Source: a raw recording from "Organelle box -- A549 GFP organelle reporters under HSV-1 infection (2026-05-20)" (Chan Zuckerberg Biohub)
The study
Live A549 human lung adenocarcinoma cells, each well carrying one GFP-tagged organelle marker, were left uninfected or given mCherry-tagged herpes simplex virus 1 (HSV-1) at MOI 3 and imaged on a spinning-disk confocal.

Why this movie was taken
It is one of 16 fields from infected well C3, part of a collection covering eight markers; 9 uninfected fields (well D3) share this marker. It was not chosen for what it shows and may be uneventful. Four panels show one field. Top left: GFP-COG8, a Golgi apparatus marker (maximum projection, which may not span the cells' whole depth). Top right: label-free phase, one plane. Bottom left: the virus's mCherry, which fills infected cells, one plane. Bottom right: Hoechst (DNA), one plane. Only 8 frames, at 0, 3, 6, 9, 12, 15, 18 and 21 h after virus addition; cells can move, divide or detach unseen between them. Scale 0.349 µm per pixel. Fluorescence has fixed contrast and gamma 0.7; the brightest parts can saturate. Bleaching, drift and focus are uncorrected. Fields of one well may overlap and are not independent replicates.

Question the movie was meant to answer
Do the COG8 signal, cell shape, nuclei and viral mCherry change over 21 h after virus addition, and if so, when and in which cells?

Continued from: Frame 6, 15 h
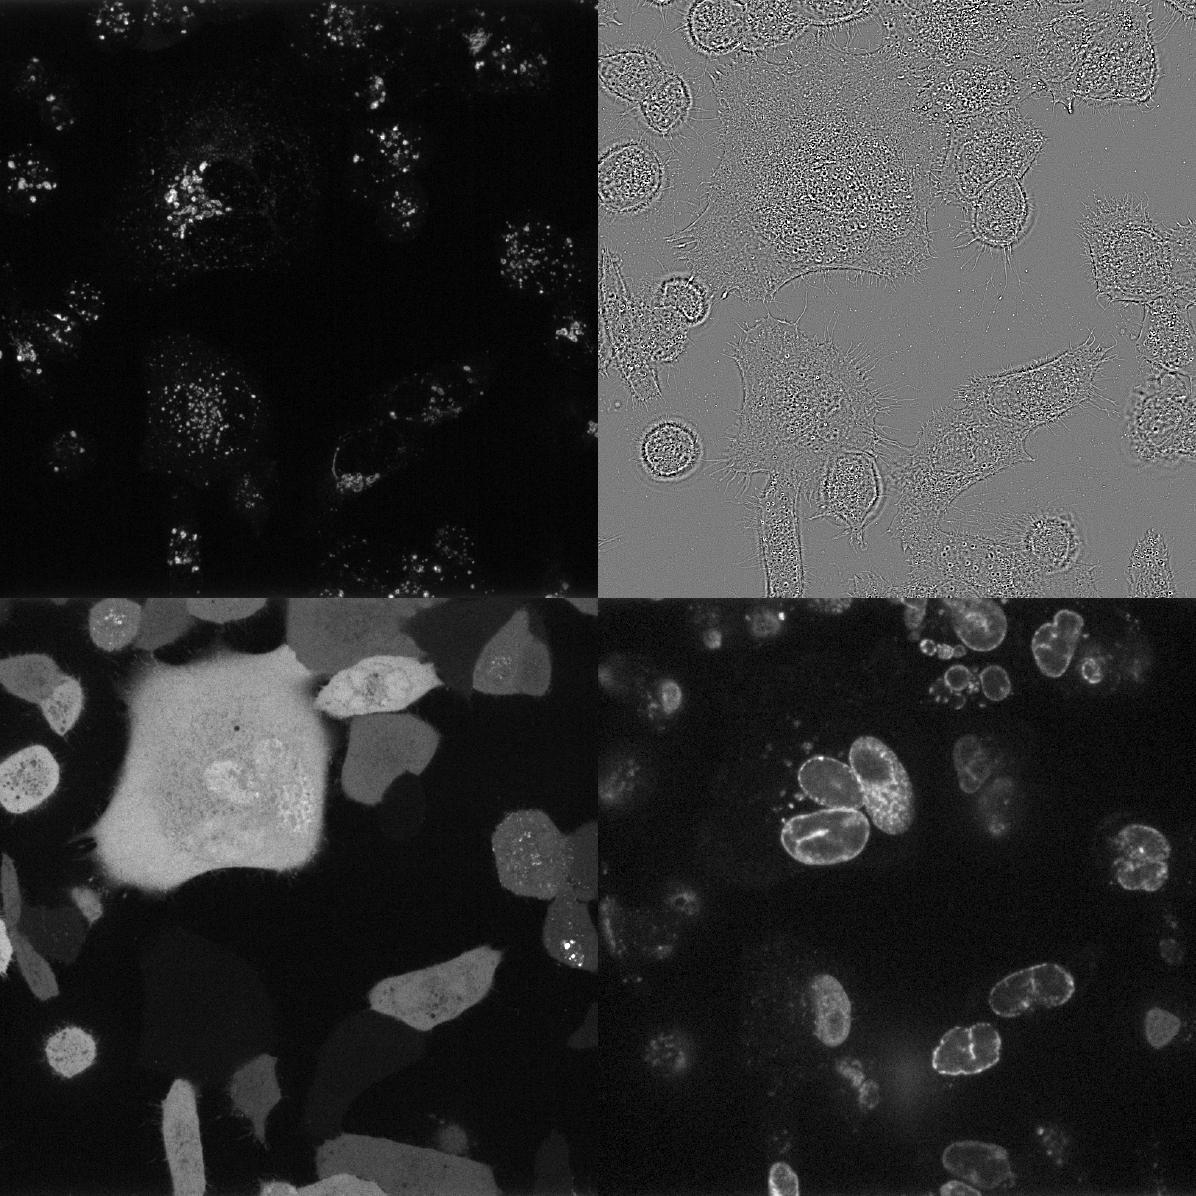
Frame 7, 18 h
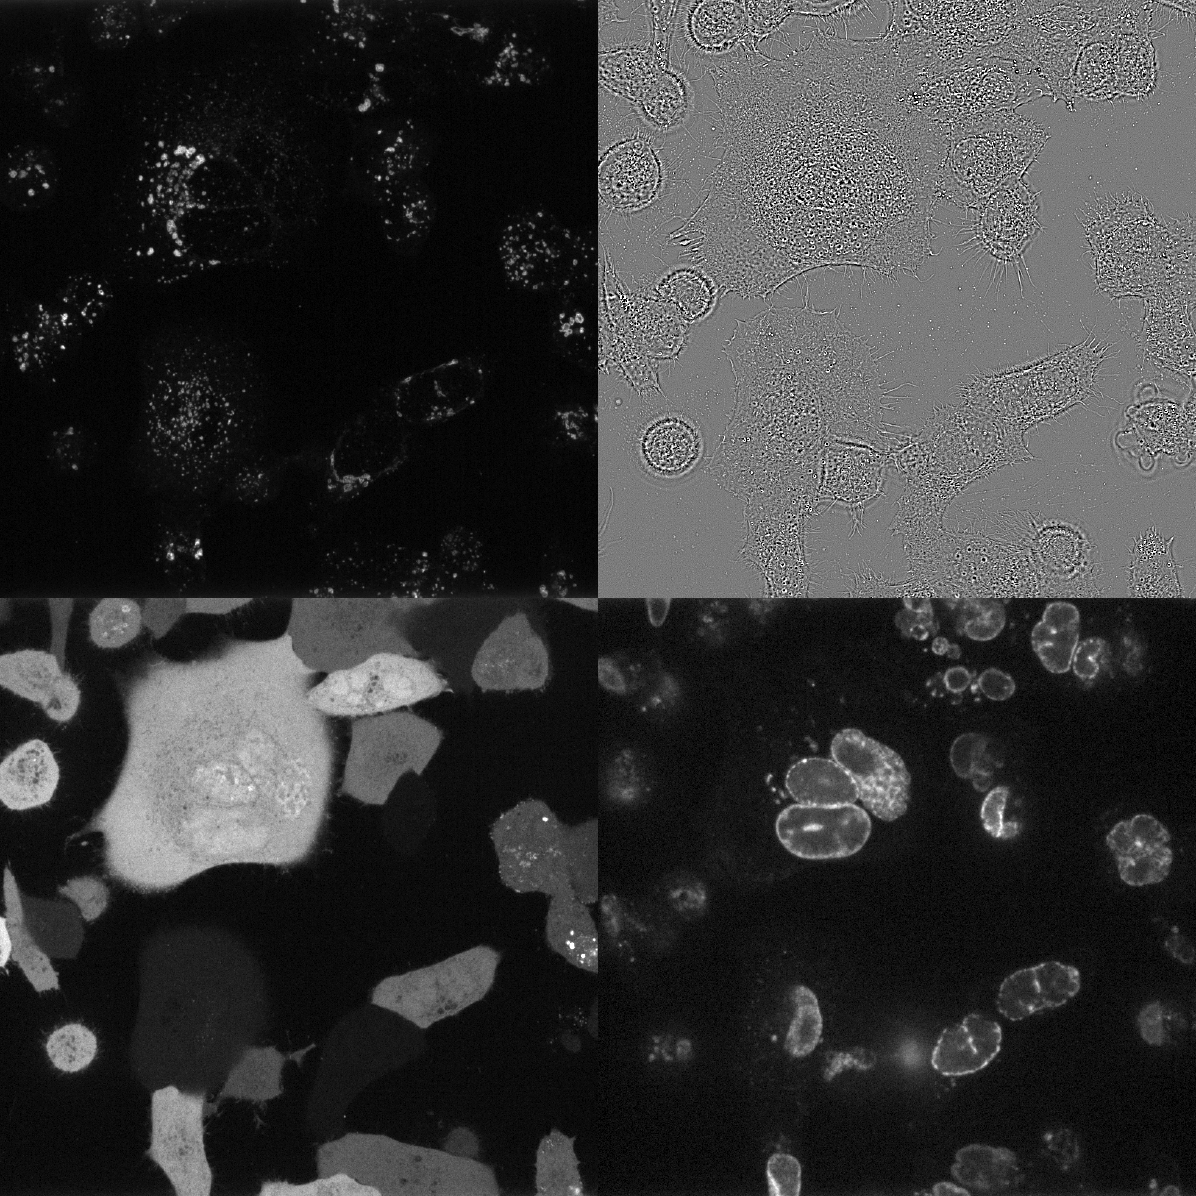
Late infection now takes hold in the giant cell, while mCherry accumulation slows in most of the brightest cells. Its mCherry rises about fourfold above background, its nucleus becomes indented with chromatin brighter at the rim, and its COG8 bodies become finer and more scattered. Because this follows a long period with dispersed Golgi but smooth chromatin, the nuclear change tracks its infection more closely than Golgi dispersal does.

The elongated cell's COG8 cluster has become a thin beaded outline around most of its nucleus, more complete than its partner's. In the trinucleate cell the clump has split into separate round bodies, with faint COG8 lines tracing more of the nuclear borders. Because these cells differ greatly in mCherry, the wrapping does not simply follow its level. Partial arcs also occur without infection, so the better sign of viral remodelling is loss of the compact Golgi together with the outline. Either Golgi tubules along the nucleus or COG8 relocating to the envelope remains possible. In the trinucleate cell, mCherry foci sharpen over one nucleus, perhaps capsid or viral protein assemblies.

One rounded cell with very little mCherry has thrown out large blebs, suggesting cortical failure and probable death. The collapsed cell survives, still faint, but its chromatin now looks bright and marginal, although refocusing could contribute.

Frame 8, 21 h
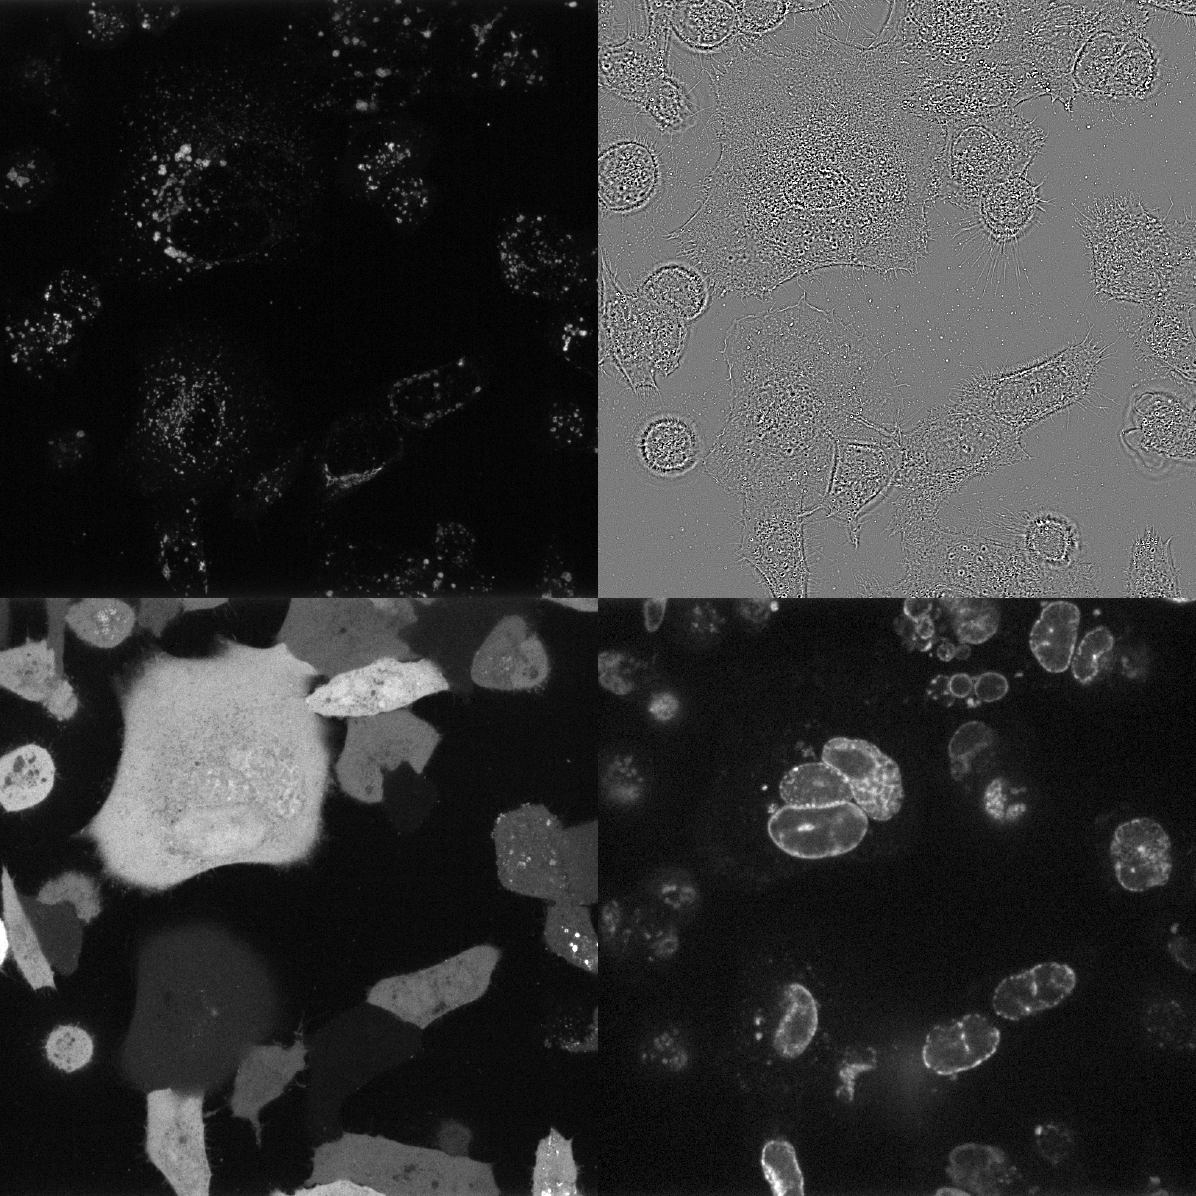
By 21 h the system is in a late, asynchronous infection in which total expression has largely plateaued, rising only about 6%, while a few cells still climb and membranes and nuclei keep remodelling. The trinucleate cell's mCherry hardly rises and its nuclear foci are less distinct, so their sharpening at 18 h may have been transient or partly focus. Its Golgi stays broken into round bodies. The elongated cell keeps its beaded perinuclear COG8 outline, making that wrapping a sustained state. Its partner's COG8 is now mainly a flattened band along one side of the nucleus, with only faint signal around the rest, and the partner remains barely mCherry-positive.

In rounded, strongly positive cells, mCherry-excluding holes have become fewer and larger, probably vacuoles merging. One four-lobed nucleus has become a rounder, mottled one, perhaps swelling as replication compartments expand.

The giant cell, the last to turn positive, is still accumulating mCherry, up by more than half since 18 h though far below the trinucleate cell, and its chromatin stays bright at the rim. The collapsed cell is rounder, its chromatin now in clumps, so late infection or death is again plausible. The blebbing cell's DNA signal has faded, consistent with death or focus loss. Yet the cell beside the giant keeps respreading, so fates remain divergent, and fusion has not visibly spread.

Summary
HSV-1 turns A549 cells from flat, joined cells with mostly compact juxtanuclear Golgi into retracted cells with fragmented Golgi and remodelled nuclei, at a pace that differs from cell to cell. At 0 h no mCherry is detectable, although two large cells already have ringed or dispersed Golgi. Viral expression is barely visible in one cell at 3 h and clear in a few at 6 h. Between 3 and 6 h three neighbouring cells, including the ringed one, almost certainly fuse into a trinucleate cell, and wide retraction and nuclear lobing also affect mCherry-negative cells. From 9 to 12 h mCherry rises steeply and appears in many more cells, COG8 scatters into round bodies, and chromatin moves to nuclear rims, probably displaced by replication compartments. By 12 h mCherry also gathers in the trinucleate cell's nuclei, which then look swollen. The giant holdout turns faintly positive at 15 h and climbs to 21 h as its chromatin becomes marginal, while total mCherry levels off. COG8 forms thin perinuclear outlines in some cells. Some cells round up or bleb, others respread, and fusion does not visibly spread beyond the trinucleate cell.

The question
Largely answered. All four features change. mCherry appears from 3–6 h and is widespread by 12–15 h. Cells retract by 6 h, when cell-free area about doubles, and rounding increases by 12 h; in two uninfected fields compared over time, gaps close instead. Nuclear lobing increases by 3 h here and in a second infected field but not consistently in uninfected ones, where it becomes common only later as cells crowd. Marginal chromatin is clear at 9–12 h, notably in the trinucleate cell, the elongated cell and its partner. Golgi scattering starts in some positive cells at 6 h and dominates at 12 h, whereas most uninfected Golgi stay compact to 21 h. COG8 signal falls by a third by 6 h and half by 21 h, while uninfected fields change by under 10% by 6 h and show no comparable loss later, so bleaching alone does not explain it. Other work also reports Golgi fragmentation late in HSV-1 infection (PMC7948757). A dispersed Golgi in large cells and partial perinuclear arcs are not specific, because uninfected cells show both. One well per condition limits the comparison, and three-hour gaps blur timing and identity.

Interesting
Three cells with separate nuclei and Golgi at 3 h share one cytoplasm and one Golgi at 6 h, as mCherry first appears there. The dim nucleus gains Hoechst while the bright ones lose it. Fusion is nearly certain, but its driver is not: newly made viral glycoproteins or incoming virions could act. The nuclei come into contact by 9 h and the Golgi shifts to one side by 12 h. Imaging every few minutes with membrane and tubulin labels, with and without a block to gB-mediated fusion, would test both.

COG8 outlines the nucleus in the elongated cell, partly in its low-mCherry partner and in the trinucleate cell. Golgi membranes may wrap the nucleus, or COG8 may move to the envelope or adjacent ER. The elongated cell's beaded outline is clear, its identity is not, and partial arcs also occur without infection. Co-staining for GM130, TGN46, lamin and an ER marker, with correlative electron microscopy, would separate these.

The partner has marginal chromatin from 9 h and a remodelled Golgi despite very weak mCherry through 21 h. Reporter level may not track infection stage, or stress may contribute. I am moderately confident of the mismatch. Staining for ICP4, ICP8 and a late glycoprotein, plus viral DNA FISH, would stage such cells.

